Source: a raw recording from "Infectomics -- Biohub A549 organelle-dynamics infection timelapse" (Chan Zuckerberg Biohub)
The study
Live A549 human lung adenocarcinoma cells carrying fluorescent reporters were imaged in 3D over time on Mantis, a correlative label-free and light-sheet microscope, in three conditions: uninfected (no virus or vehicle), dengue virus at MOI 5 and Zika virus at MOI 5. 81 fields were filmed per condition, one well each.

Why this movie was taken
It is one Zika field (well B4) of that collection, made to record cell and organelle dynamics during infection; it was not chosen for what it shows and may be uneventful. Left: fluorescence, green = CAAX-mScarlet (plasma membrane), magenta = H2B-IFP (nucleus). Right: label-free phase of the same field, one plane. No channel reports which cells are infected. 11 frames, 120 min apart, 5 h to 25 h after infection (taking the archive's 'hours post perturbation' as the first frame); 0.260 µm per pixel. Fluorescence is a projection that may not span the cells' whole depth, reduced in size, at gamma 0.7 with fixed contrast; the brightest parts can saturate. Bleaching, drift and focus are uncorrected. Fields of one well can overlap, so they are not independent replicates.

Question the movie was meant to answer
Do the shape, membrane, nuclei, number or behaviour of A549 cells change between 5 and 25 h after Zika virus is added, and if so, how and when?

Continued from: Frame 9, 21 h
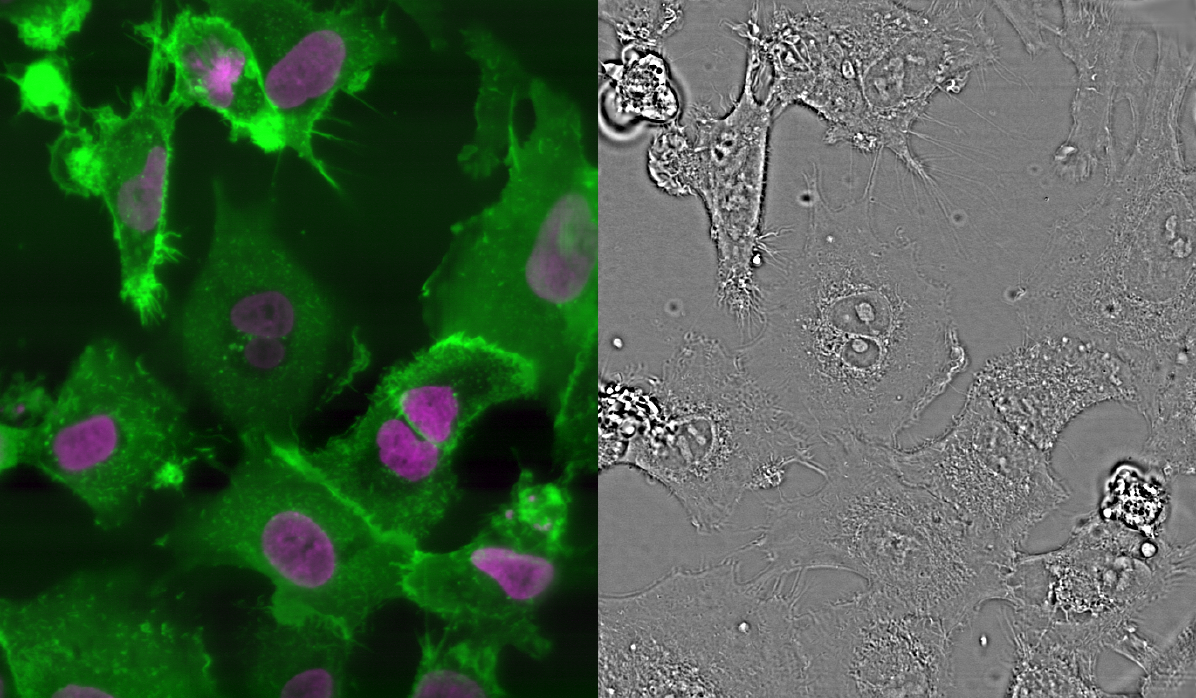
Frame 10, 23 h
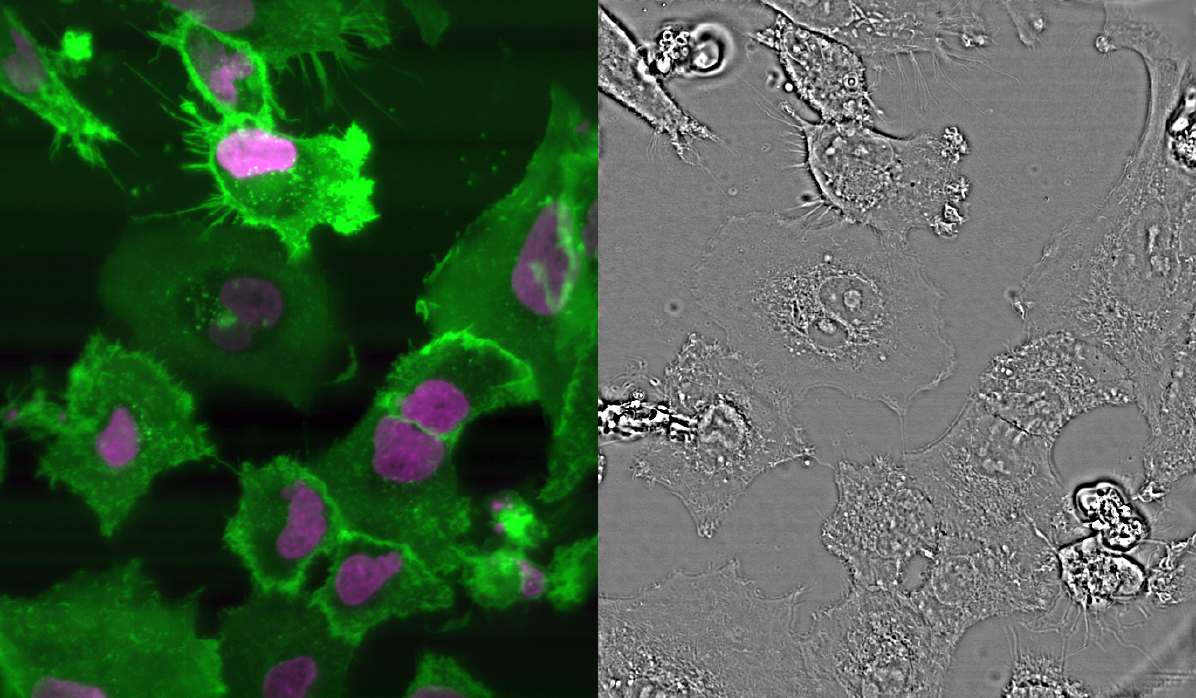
Division and death now seem to proceed side by side. A membrane-rich border, matched by a line in phase, separates the two nuclei by the right-hand gap, so cytokinesis is probably complete and the 21 h division gains support. Below them, the large oval nucleus has gone and two smaller, bent nuclei, together carrying about as much H2B as it did, occupy adjoining compact cells. This is probably a second division, with daughters re-spreading, though cells could have migrated in.

The vacuolated cell has probably died: a shrunken, blebbed body with retraction fibres and a small H2B remnant lies in its place. Its nuclear recovery at 21 h therefore did not mean lasting survival.

Near the top, a cell with strong H2B has come in against the uneven-H2B cell, its dense ruffles or blebs facing open space. It is probably a newcomer: its nucleus holds more than twice the total H2B that the oval nucleus had, and contraction can concentrate H2B but not add it. The oval-nucleus cell has probably moved up, since a dimmer oval nucleus lies at the top edge above fresh retraction fibres. The spindle cell has probably crawled to the upper-left edge.

The central cell spreads widely and gathers CAAX-rich puncta beside both chromatin bodies, probably endosomes or Golgi. None of this identifies infection.

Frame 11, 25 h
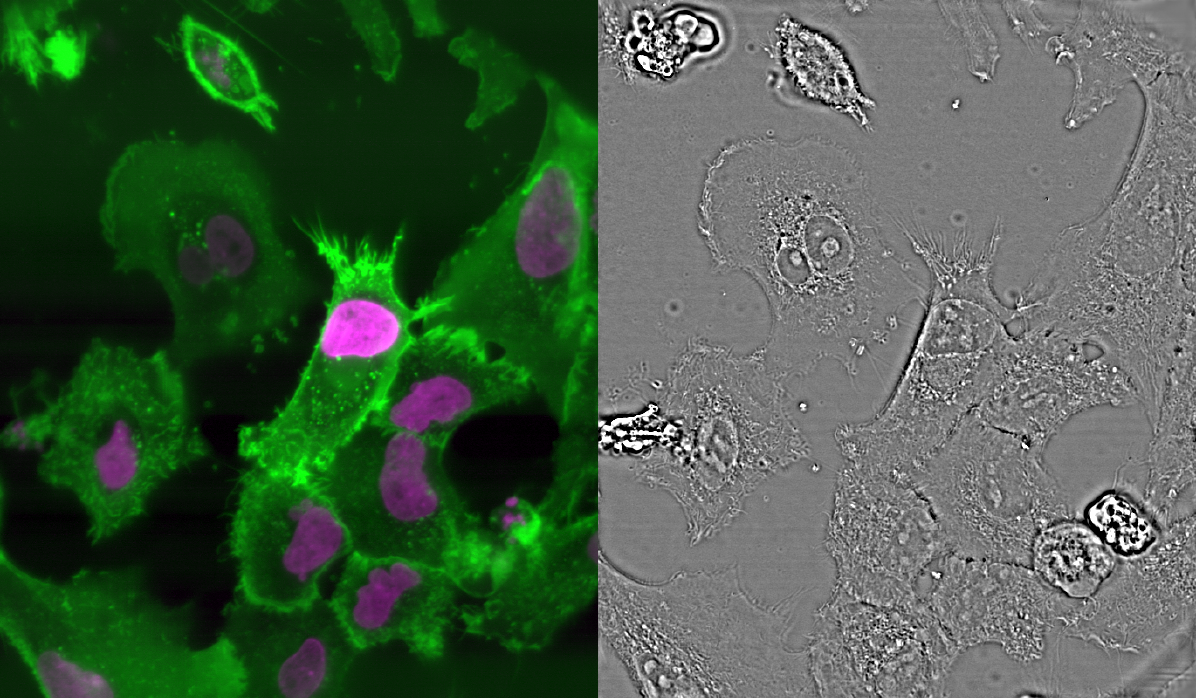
The strongly H2B-positive cell is migrating fast: it leaves the upper group, moves more than two nuclear lengths past the central cell, about 27 µm/h on average, and joins the daughters by the right-hand gap. It is now polarised, with retraction fibres marking its rear, its nucleus toward that end and CAAX-rich puncta, probably endosomes, between nucleus and ruffled front. Actin-driven protrusion with myosin-driven rear release would produce this. Its H2B stays strong after re-spreading, as expected of a newcomer with high reporter expression rather than a nucleus brightened by contraction.

The uneven-H2B cell, having lost that neighbour, has probably contracted into an isolated spindle with weak H2B; death is not shown. The central cell crawls the opposite way behind a curved ruffle, keeping both chromatin bodies.

Both probable daughter pairs persist with intact nuclei. The vacuolated cell's remnant has lost its retraction fibres and nearly all its H2B, supporting death. Death, division and migration therefore coexist by 25 h. Uninfected fields of the same experiment are nearly confluent at this time and show no such group of blebbed bodies, but without infection labelling no single event here can be attributed to Zika.

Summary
A549 cells hold a loose sheet together by balancing actin-driven spreading and adhesion against myosin contraction. CAAX-mScarlet follows their membranes and H2B-IFP their chromatin. From 5 to 15 h they mostly migrated, swapped neighbours and closed gaps. Contracted cells, ruffles, folded nuclei and a nuclear bud showed no clear progression to death, although some cells could not be tracked and the H2B-poor edge cell's fate is unknown.

At 17 h the upper sheet came apart. By 19 h three blebbed bodies had appeared, two containing H2B fragments, a pattern that fits apoptosis. The vacuolated cell probably died by 23 h. Two nuclei replaced one beside the right-hand gap at 21 h, with the same total H2B, and had a membrane between them at 23 h, so division is probable; a second probable pair appeared below at 23 h. At 25 h a strongly H2B-positive newcomer crawled down to these daughters, while the upper region was left sparse. The two-bodied central cell survived from 5 to 25 h. The granular cell of 5 h, probably the later compact and then spindle cell, was alive when last followed at 23 h.

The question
The movie answers this partly. Change over time is clear: the sheet is nearly continuous at 11–15 h, loses contacts at 17 h, contains probable dying cells from 19 h, and is sparse above at 25 h. About 15 nuclei are in view at 15 h and 11 at 25 h, but death, division and migration across the frame all affect that count. Nuclei are irregular in several cells at 5 h, mostly oval at 11–15 h and often bent again at 25 h, so shape shows no one-way trend.

Three uninfected fields filmed alike, two of them overlapping, went the other way: from 14–15 nuclei at 5 h to 22–25 at 25 h, nearly confluent, with divisions and no comparable group of blebbed bodies. Two other Zika fields also developed blebbed or strongly granular cells, mainly from 21 to 25 h, but stayed nearly confluent. Late cell damage therefore goes with the Zika well here, whereas the sparse sheet is peculiar to this field. That makes imaging alone an unlikely cause of the damage, but each condition is one well, fields are few and infected cells are unmarked, so Zika is a plausible cause rather than a shown one. In A549 cells infected in other work, apoptosis was moderate and late, around 48 h for one isolate (PMC6912272), so 19 h would be early. Two-hour gaps also hide how cells died or divided.

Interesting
1. The central cell kept one large and one small chromatin body from 5 to 25 h, each with a nucleolus in phase from at least 11 h. It predates any likely late effect of infection. CAAX-rich puncta lay near these bodies throughout and were most extensive at 23 h. I am confident the arrangement is stable, but not whether the bodies are connected. 3D lamin staining would test this; Golgi, endosome and viral double-stranded RNA markers would test the puncta, since Zika replication vesicles can cluster on one side of the nucleus in A549 cells (PMC13288479).

2. The vacuolated cell's nucleus was squeezed at 19 h, thickened at 21 h, and the cell probably died by 23 h. Vacuoles could mark reversible stress before death; vacuolation is also reported in Zika-infected neural progenitors (PMC7697661). Confidence is moderate for the sequence, low for its cause. Ten-minute imaging with caspase, ER and viral markers would help.

3. Probable daughters appeared near dying cells and had bent nuclei at 25 h. Similar bent, knobbed nuclei follow a probable division in an uninfected field, so they need not signal infection. Division could be compensatory, as when apoptotic bodies stimulate neighbouring epithelial stem cells in living tissue (PMC6400930), but uninfected cells divide too, so coincidence is equally possible. Confidence in the first division is moderate to high, in any link low. Frequent imaging and caspase inhibition, scoring nearby divisions, would test it.

